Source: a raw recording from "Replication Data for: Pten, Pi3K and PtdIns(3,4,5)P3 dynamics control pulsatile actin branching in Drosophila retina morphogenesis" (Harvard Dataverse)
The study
Live confocal imaging of the Drosophila retina (pupal, inferred; exact age not recorded), comparing wild-type eyes with eyes altered for Pten, Pi3K or Rac, using reporters of junctions, F-actin, myosin II and signalling proteins. General knowledge: Pi3K makes the lipid PIP3 and Pten removes it; each ommatidium shows four cone cells inside two primary pigment cells, surrounded by lattice cells and bristles.

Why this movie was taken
It is one of six laser-ablation movies (three per eye, one wild-type and one pten3 eye), collected to compare the response to cutting a cell contact. This is ablation 2 of 3 in the pten3 mutant eye (EGUF method), made about 2 min apart, so an earlier cut may be in view from the start. Grey: alpha-Catenin::Venus, marking adherens junctions. Single panel, face-on view, single confocal plane, cropped, smoothed and enlarged 2x; 0.050 µm per pixel; 120 frames, 0.5 s apart (archive note; no printed clock), 0 to 59.5 s. The time and position of the cut, and any pause for it, are not recorded (inferred: within the first few seconds). Movement out of the plane cannot be followed; frame-to-frame graininess is photon noise.

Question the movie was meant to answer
After one contact is cut in a pten3 mutant eye, do the nearby junctions move or change, and if so where, how far and how fast?

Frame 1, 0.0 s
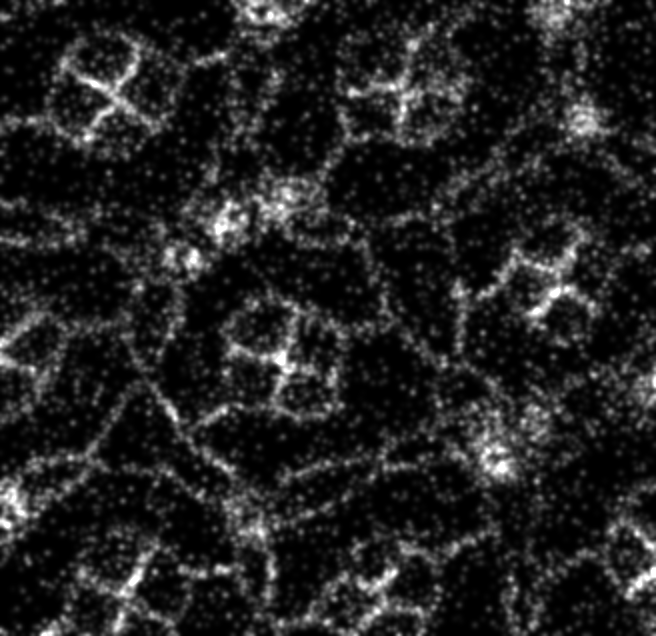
The Drosophila retinal epithelium is held together by adherens junctions, where α-Catenin couples the cadherin complex to cortical actin, so its Venus signal outlines the network that carries tension between cells. In each ommatidium, four cone cells meet at strongly labelled central contacts. Two large primary pigment cells wrap them, their outlines much fainter, and join each other at short contacts on opposite sides of the quartet. Narrow lattice cells fill the space between ommatidia, and the compact, intense clusters among them are probably bristle groups, whose small apices crowd a lot of junction together.

In other epithelia, actomyosin pulls on contacts while neighbours and the cortex resist. Cutting a contact releases that balance: its end vertices recoil, with an initial speed reflecting tension relative to drag. Without Pten, PIP3 should rise, which could change Rac activity, actin or myosin, and therefore this tension; the ablation tests that.

The network already carries one wound. The lattice cell between the central ommatidium and its right-hand neighbour is about 4 µm across, far wider than the other lattice cells, and it lies where the first cut in this eye parted two lattice cells. On the opposite side the lattice is still closed: a spindle-shaped lattice cell above and a triangular one below meet at a narrow pinch between the two ommatidia. Faint or broken stretches elsewhere are mostly weak signal. One frame cannot reveal tension or motion.

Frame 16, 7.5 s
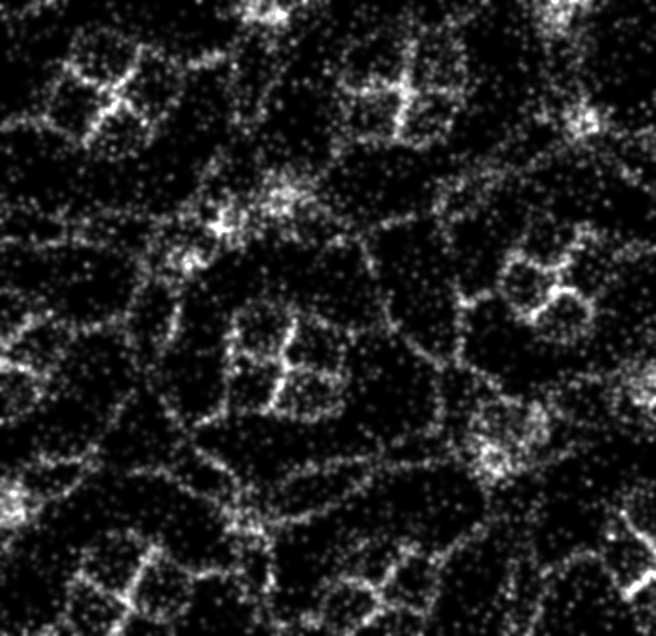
One lattice contact loses part of its α-Catenin but does not yet open. At the pinch between the central ommatidium and its left-hand neighbour, where the upper and lower lattice cells meet, the junction signal drops abruptly by about a third at 2.5 s and stays low on average to 7.5 s. This is probably the cut: in three other ablations of this set, the signal at the cut contact falls in the same frame.

The flanking strands nevertheless stay together. They still converge on the pinch, and their spacing about 1 µm below it stays near 1.9–2.0 µm, with any early widening no more than about 0.2 µm. Single frames in which the strands seem separate are explained by photon noise on a weakened junction. A fully severed tensile contact should recoil within seconds, as the other cuts in this eye do. Here the laser probably bleached or damaged the contact while remaining cortex or adhesion still held; low tension is another possibility.

Elsewhere, cone quartets stay closed and nearly stationary, and lattice edges on the ommatidium's far side only fade in and out. No mechanical response can yet be measured.

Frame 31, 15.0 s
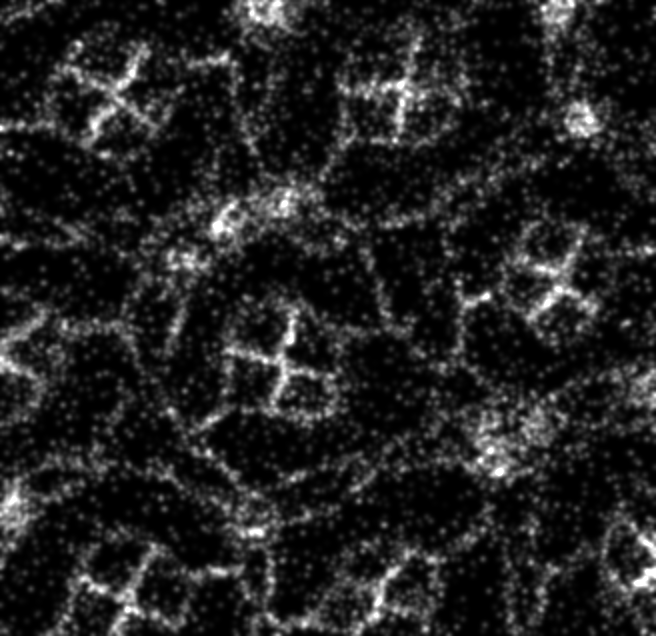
The weakened lattice contact still holds, so the junction network remains close to mechanical balance. Beside the central ommatidium, the two strands keep converging on the pinch, and about 1 µm below it their spacing stays at 1.9–2.1 µm until about 14 s, with no measurable trend. Some α-Catenin remains there and even strengthens around 12–13 s, so the upper and lower lattice cells probably still share a junction or a residual cortical link. With no recoil yet, either the contact was only partly severed or it carried little load. Fading of the neighbour's strand in single frames, as at 15 s, is photon noise on a thin junction.

On the opposite side, the lattice junctions and the primary pigment cell contact sharpen and dim repeatedly. They are clear at 12.5 s, and several are weak by 15 s, yet their vertices stay in place to within about 0.1 µm. Photon noise and small focus changes explain this better than loss of adhesion. The wide lattice cell left by the first cut hardly changes width. Cone quartets remain closed, and α-Catenin does not accumulate around the weakened contact beyond its starting level, so no repair response is evident.

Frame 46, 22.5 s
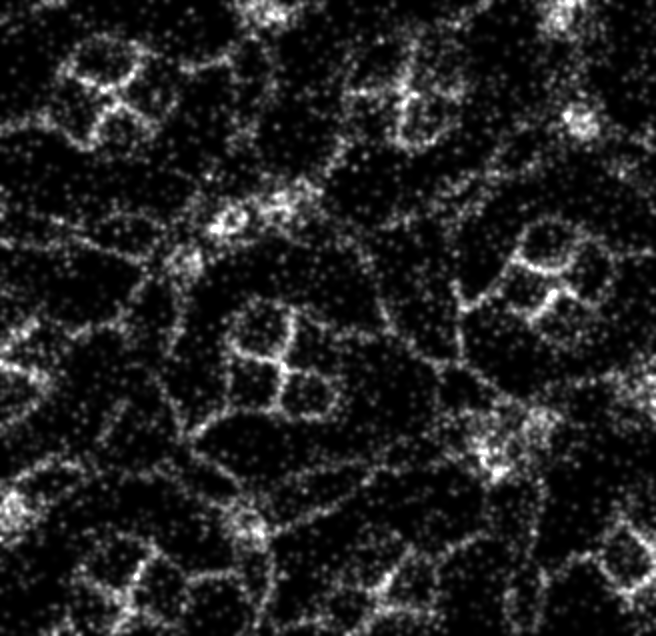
The damaged lattice contact now gives way, and the junctions flanking it begin to move apart. From about 14–15 s the strands of the central ommatidium and its left-hand neighbour separate steadily: about 1 µm below the pinch their spacing grows from about 2.0 to 2.5 µm by 22.5 s, roughly 0.06 µm/s. The spindle-shaped cell above widens more slowly. The α-Catenin signal at the pinch drops toward the level inside cells, and the sharp crossing frays. The two sides move in opposite directions while the rest of the tissue stays sharp, so a focus shift cannot explain this. Tension carried across the contact is probably being released as its last links fail, and the slow pace suggests gradual yielding or strong drag.

Between the central ommatidium and its right-hand neighbour, the lattice cell widened by the first cut tapers to two vertices about 1–2 µm apart. The short contact between them looks open at 19.0 s but is traceable again at 22.5 s, without a sustained change in spacing. The neighbour's primary pigment cell contact, truncated at 15.0 s, is now continuous to its cone quartet; flicker explains this better than junctions breaking and reforming within seconds. Cone quartets stay closed, and α-Catenin shows no local build-up.

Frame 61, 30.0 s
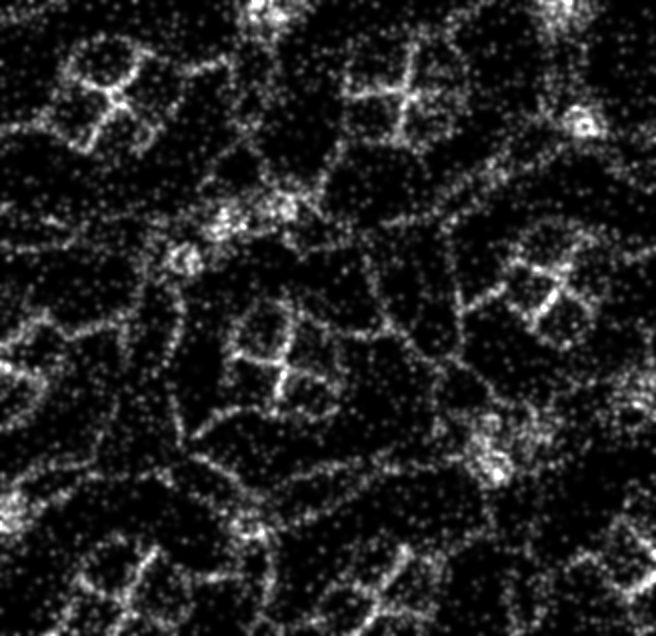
The lattice keeps opening at the damaged contact. About 1 µm below the former pinch, the strands move from about 2.5 to 2.9 µm apart, still near 0.06 µm/s, and the spindle-shaped cell above widens at its lower end from about 2.0 to 2.4 µm. The central ommatidium's strand and its neighbour's move outward by similar amounts, as expected if a contact pulling the two ommatidia's borders together has been lost.

The central ommatidium's strand still bends slightly toward the old pinch, where a faint patch of α-Catenin remains beside it. This is probably a remnant of the old contact, which no longer spans the gap. The triangular lattice cell below becomes broader and easier to outline, and from 26.0 s its junction with the left-hand neighbour can be followed down to the vertex shared with the ommatidium below.

The anchoring points move much less. The vertex where the primary pigment cell contact meets the lattice has shifted by only about 0.1 µm; that contact seems detached at 26.0 and 30.0 s but meets the lattice at 25.0 and 29.0 s, so weak signal is likelier than adhesion failing. No closure or α-Catenin build-up is evident, and cone quartets keep their shape.

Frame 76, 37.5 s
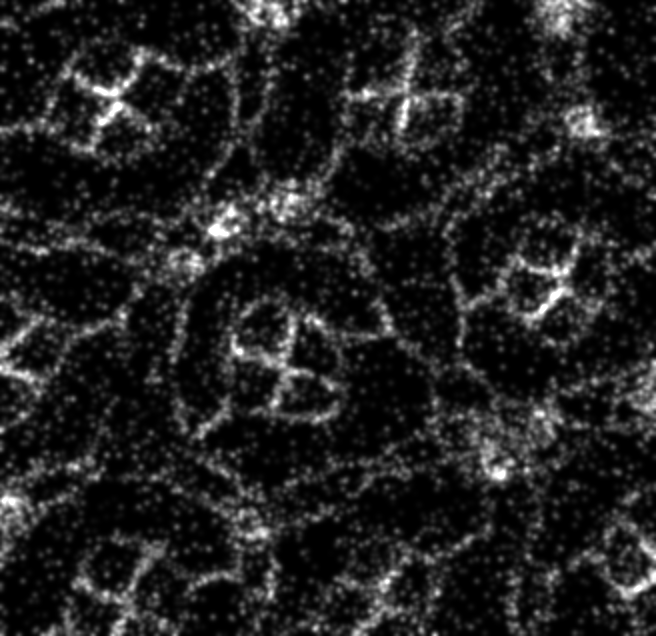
The lattice continues to yield, with both flanking junctions still moving outward. About 1 µm below the former pinch, the strands widen from about 2.9 to 3.3 µm, and each has now moved roughly 0.7–0.8 µm from its starting place. The lower end of the spindle-shaped cell widens in step, so the upper and lower lattice cells increasingly share one open outline with no junction visible between them.

The central ommatidium's strand loses its inward bend over these seconds and becomes a smooth line between the bristle group and the primary pigment cell vertex. Such straightening fits a junction pulled between its two ends once the sideways tether at the pinch has gone. Its apparent swings between leaning and straight in single frames come from photon noise. A faint α-Catenin fragment stays near the old pinch as the strand leaves it, probably a leftover piece of the severed contact.

The vertices on the ommatidium's opposite side hold their spacing, while the lower primary pigment cell vertex has shifted toward the central ommatidium by only about 0.15–0.2 µm. Release is therefore concentrated within a few micrometres of the lost contact. Cone quartets stay closed, and no sustained α-Catenin build-up suggests repair.

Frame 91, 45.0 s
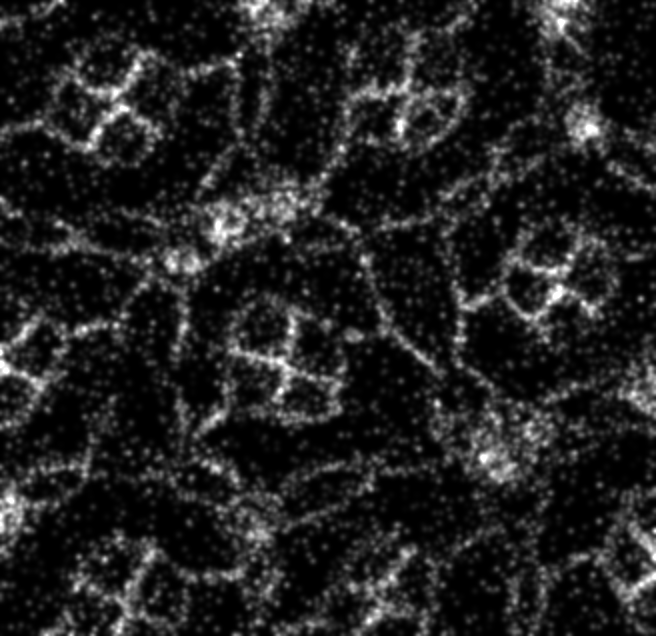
The opening in the lattice is still growing but more slowly. About 1 µm below the former pinch, the strands move from about 3.3 to 3.6 µm apart, and the lower end of the spindle-shaped cell reaches about 3 µm. A declining speed fits tissue relaxing toward a new balance, as released tension meets drag and the resistance of the surrounding junctions. In the pupal wing, most of the displacement after ablation likewise follows a slow timescale of about 20 s (PMC10843330). Around 41.0 s the junctions on both sides of the gap can be followed, without an α-Catenin bridge between them; by 45.0 s the central ommatidium's strand runs almost straight.

The bristle groups change most in intensity: their small rings sharpen and blur, while the lattice strands above them break up at 39.0 s and converge again by 45.0 s in nearly the same place. These crowded apices probably shift slightly through focus; remodelling is unlikely to reverse so fast. On the central ommatidium's right, the primary pigment cell contact is visible at 44.0 s but mostly faint at 45.0 s, as its adjoining lattice junction sharpens, so adhesion loss is unlikely. Cone quartets stay closed, and no sustained α-Catenin build-up suggests repair.

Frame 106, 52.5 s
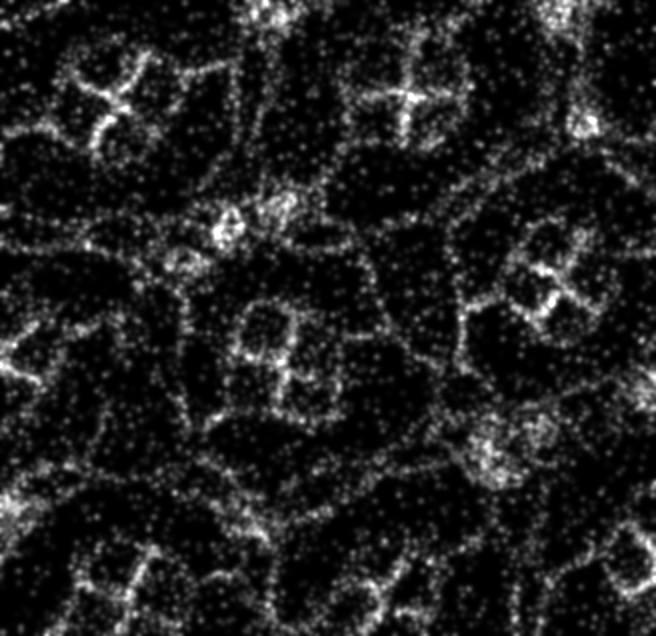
The lattice is nearing a new balance around an opening that still creeps wider. About 1 µm below the former pinch, the strands move only from about 3.6 to 3.8 µm apart, roughly 0.025 µm/s, less than half the speed at which they first parted. The gap between them now holds no more α-Catenin than the cell interiors, so no new junction has formed between the upper and lower lattice cells. The central ommatidium's strand is almost straight. Its lower end, where the primary pigment cell contact joins, has been drawn about 0.3 µm toward the ommatidium, much less than the strand itself has moved.

On the central ommatidium's right, its primary pigment cell contact, mostly faint at 45.0 s, can be traced between the cone quartet and the lattice at 46.0, 47.5 and 51.0 s. It reappears in the same place, which supports continued adhesion. The two lattice vertices beyond it look closer at 49.0–50.0 s, but are again about 1–2 µm apart at 52.5 s, so this is not sustained shortening of their shared contact. Below the central ommatidium, a lattice cell shows both long edges at 49.0–50.0 s, then loses much of its upper edge by 52.5 s, probably through weak signal. Cone quartets stay closed, and α-Catenin shows no lasting build-up.

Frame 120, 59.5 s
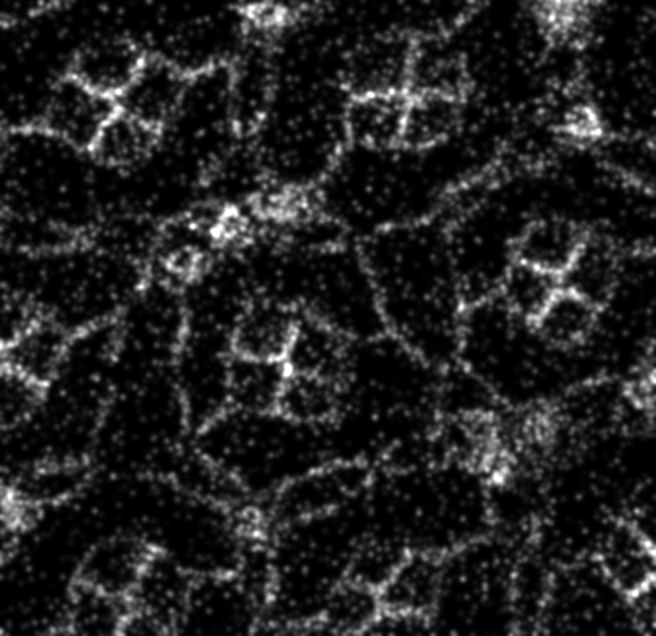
The lattice ends the minute with a wide opening where two lattice cells had met, nearly settled but not repaired. About 1 µm below the former pinch the strands are now about 3.9 µm apart, against 1.9 µm at the start, and they are still creeping outward at about 0.02 µm/s. The neighbour's strand has moved about 1.1 µm and the central ommatidium's about 0.9 µm. No α-Catenin bridge crosses the gap, and the upper and lower lattice cells share one outline with no visible junction between them.

The displacement is local. The nearest vertices, including the one where the primary pigment cell contact joins the lattice, have moved about 0.3–0.5 µm, whereas the cone quartet and the vertices on the ommatidium's opposite side have stayed within about 0.1 µm. Cone quartets stay closed. The lattice cell below the central ommatidium that had lost much of its upper edge at 52.5 s shows both long edges again by 59.5 s, so that junction was weakly imaged, not dismantled.

This slow, two-sided opening fits tension across the lattice contact being released against strong drag. Whether Pten loss altered that tension needs matched wild-type cuts.

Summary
Adherens junctions, marked by α-Catenin, link the retinal epithelium into a network in which actomyosin pull is balanced by neighbouring cells. At the start, an upper and a lower lattice cell meet at a narrow pinch between the central ommatidium and its left-hand neighbour. The unusually wide lattice cell on the ommatidium's other side was opened by the first cut in this eye.

At 2.5 s the α-Catenin signal at the pinch drops by about a third, the same frame in which three other cuts of this set strike, so this is probably the cut. The flanking strands stay together, however, until about 14 s. They then part steadily, fastest between about 14 and 36 s and more slowly afterwards, while the signal between them falls to the level inside cells. By the end the upper and lower lattice cells share one outline with no junction visible between them. Cone quartets stay closed, and no α-Catenin bridge or lasting build-up shows repair.

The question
Yes. The junctions flanking the pinch moved apart. About 1 µm below it their spacing stayed near 1.9 µm until about 14 s, then grew to 3.9 µm: 1.1 µm on the neighbour's side and 0.9 µm on the central ommatidium's. Across the old pinch itself the final gap is roughly 3.4 µm. The rate was about 0.04–0.06 µm/s between 14 and 36 s, up to about 0.1 µm/s closest to the pinch, and about 0.02 µm/s after 40 s. The nearest vertices moved 0.3–0.5 µm; the cone quartet and the lattice on the ommatidium's far side moved no more than about 0.1 µm. The early 1 µm separation suggested by single frames was noise. The opening is two-sided and steady while the tissue stays sharp, so focus does not explain it.

The cut time is inferred, not recorded. One delayed opening cannot show whether Pten loss altered tension; that needs matched, complete cuts in both genotypes.

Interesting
1. The contact lost signal at 2.5 s but opened only about 11–12 s later. The other two cuts in this eye, and one wild-type cut, began opening within about 1 s of the signal drop. The laser may have left some cortex or adhesion intact, which then yielded under load; a later second exposure cannot be excluded. Confidence is high for the delay, low for its cause. Myosin or F-actin imaging with a logged laser pulse would test it.

2. Displacement falls from about 1 µm beside the gap to about 0.1 µm beyond the central ommatidium's cone quartet. The vertex where the primary pigment cell contact joins the lattice moved only about a third as far as the strand, so that contact may help anchor the lattice. Confidence is high for the decay, low for the cause. Cutting that contact first, then repeating the lattice cut, would test it.

3. Cone–cone contacts carry more α-Catenin than most lattice edges, and several quartets meet almost at a four-way point. In wild-type retina, cone–cone contacts hold N-cadherin, less myosin II and lower tension than other contacts (PMC5443664), so strong α-Catenin here need not mean strong pull. Confidence is high for the intensity, low for the geometry and function. Cuts of cone contacts in both genotypes would test it.

